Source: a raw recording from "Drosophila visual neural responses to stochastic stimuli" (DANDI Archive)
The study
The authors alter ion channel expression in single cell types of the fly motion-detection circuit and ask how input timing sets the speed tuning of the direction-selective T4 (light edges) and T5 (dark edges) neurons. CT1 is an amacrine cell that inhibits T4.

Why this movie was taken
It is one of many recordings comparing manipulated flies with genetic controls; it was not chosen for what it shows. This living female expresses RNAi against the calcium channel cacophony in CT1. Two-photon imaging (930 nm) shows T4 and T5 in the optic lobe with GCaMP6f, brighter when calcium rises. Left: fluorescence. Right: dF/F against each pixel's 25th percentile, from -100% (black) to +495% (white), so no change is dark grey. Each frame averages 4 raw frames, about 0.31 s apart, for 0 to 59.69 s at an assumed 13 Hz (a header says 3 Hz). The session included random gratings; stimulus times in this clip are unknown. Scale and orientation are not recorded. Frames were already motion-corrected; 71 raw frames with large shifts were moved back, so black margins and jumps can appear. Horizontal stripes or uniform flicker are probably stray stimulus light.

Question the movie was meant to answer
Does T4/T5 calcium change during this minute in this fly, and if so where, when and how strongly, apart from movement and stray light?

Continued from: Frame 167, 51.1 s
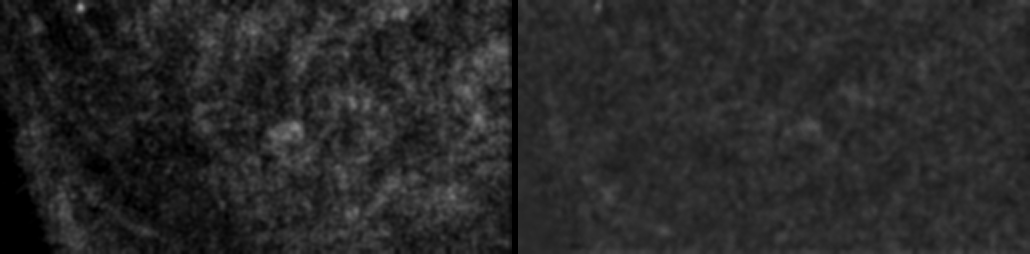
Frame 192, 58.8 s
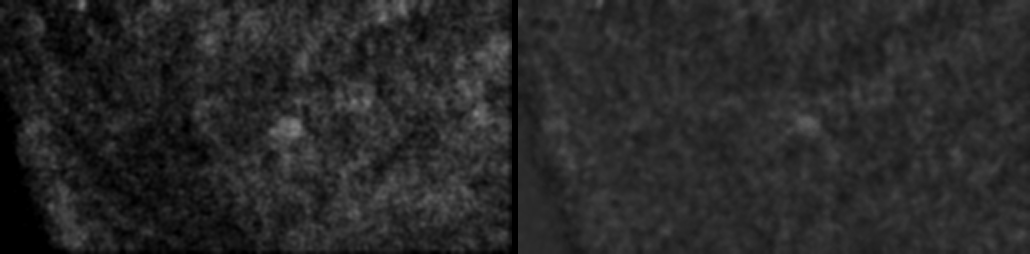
The T4/T5 population stays near resting calcium to the end of this stretch, with no third strong episode. The central patch is the main exception: its dF/F climbs from about +55% to +75% between 51 and 58.8 s, continuing a slow rise that has been plain since 37 s. A single GCaMP6f transient would fade much sooner, so either calcium is slowly climbing in these processes or gradual axial drift is bringing more labelled membrane into focus. The bright body beside the neuropil has meanwhile faded over the minute, and slow drift could explain both, although bleaching could dim that body too. Faint streaks beside the patch, clearest at 56.3 s, barely exceed noise.

Over the minute, then, T4/T5 calcium probably rose strongly but locally near 11.4–14.5 s and 33.5–36 s, and more weakly near 23.7–25 and 45.5–47.5 s. The first and second weak sweeps each ran the same way as the strong one before them. Both strong episodes exceed the display scale, so their amplitudes are unreliable, and CT1's effect remains untested.

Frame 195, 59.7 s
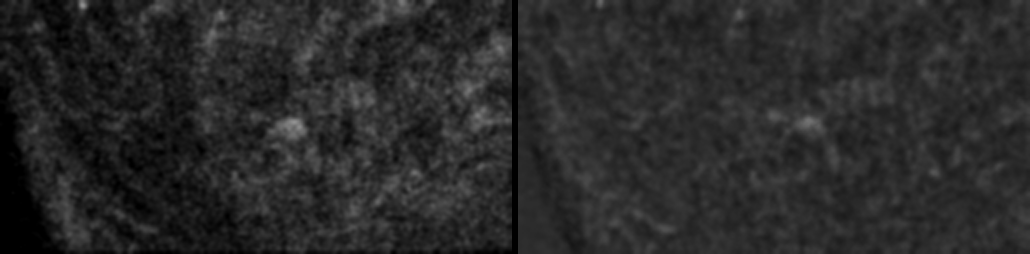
The T4/T5 population ends the minute close to resting calcium, with no new strong response. The processes around the central patch may be slightly raised: a small neighbouring profile and a thin branch running away from the patch stay faintly visible in dF/F from 59.1 to 59.7 s, while the patch keeps its modest elevation. Together they look like parts of one arbor or bundle, so weak calcium entry is possible.

A small depth shift is at least as likely. The curved neurite near the tissue margin shows faintly at 59.1 s, is nearly lost at 59.4 s and is clear again at 59.7 s, as if the tissue were jittering through focus. A faint, regularly striped group beyond the patch flickers similarly; it might be repeated columnar processes, but it is too weak and unsteady to count as a response. The absence of a larger rise says nothing about CT1 without stimulus times and a control.

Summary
T4 and T5 neurons turn timed excitation and inhibition from neighbouring points into responses to motion in one direction; GCaMP6f reports the calcium that enters when they are excited. CT1 supplies part of that inhibition, and cacophony knockdown should weaken its transmitter release.

The T4/T5 processes stayed near resting calcium for about 11 s. Calcium then swept through them in four brief episodes. From 11.4 to 14.5 s strong activity began beside the tissue margin and passed inward, in two groups, to the far side of the neuropil. A weaker sweep took the same direction from 23.7 to about 25.2 s. From 33.5 to 36 s a strong sweep ran the opposite way, toward the margin, along a different band, and from 45.5 to 47.5 s a weaker one followed it. Between episodes the cells were at rest. A central patch brightened slowly through the minute.

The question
Yes, very probably. T4/T5 calcium rose four times, in small groups of neighbouring processes rather than across the population at once. The weak sweeps, and the start of both strong ones, involved no large realignment; during the rest, inactive neuropil kept its places and most of its texture. Most of the five comparison flies, controls included, brighten near 12, 34 and 46 s, and more weakly near 24 s, and another knockdown fly shows the same reversal of direction with no empty margins. The responses are therefore probably locked to a shared stimulus.

The weak sweeps reached about +240% and +210% dF/F at their brightest points; the strong ones reached the top of the scale (+495%), so their true strength is unknown. A small additive glow from about 10 to 22–26 s and 33 to 47–50 s is probably stray screen light. T4 cannot be separated from T5, small depth changes are not excluded, and CT1's effect is untested.

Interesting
1. The sweeps reversed: two ran away from the margin, then two toward it, and the two strong ones used separate bands. Moving edges crossing a retinotopic map in opposite directions, exciting subtypes in different layers, would do this. Confidence is high in the order, moderate in the cause. Stimulus records and layer markers would test it.

2. The strong sweeps came as the field's glow rose and the weak ones as it fell. Bright edges exciting T4 and dark edges exciting T5 could explain this; the difference in strength may reflect the imaged plane. Confidence is low to moderate. Separate T4 and T5 labels with known edge polarity would decide.

3. Large realignments accompanied both strong sweeps, growing when activity was near the margin and shrinking when it was far, whichever way it travelled. Bright activity probably misled the alignment; true brain movement is less likely but possible. A calcium-insensitive fluorophore would settle it, and would also show whether the central patch's slow rise is focus drift.

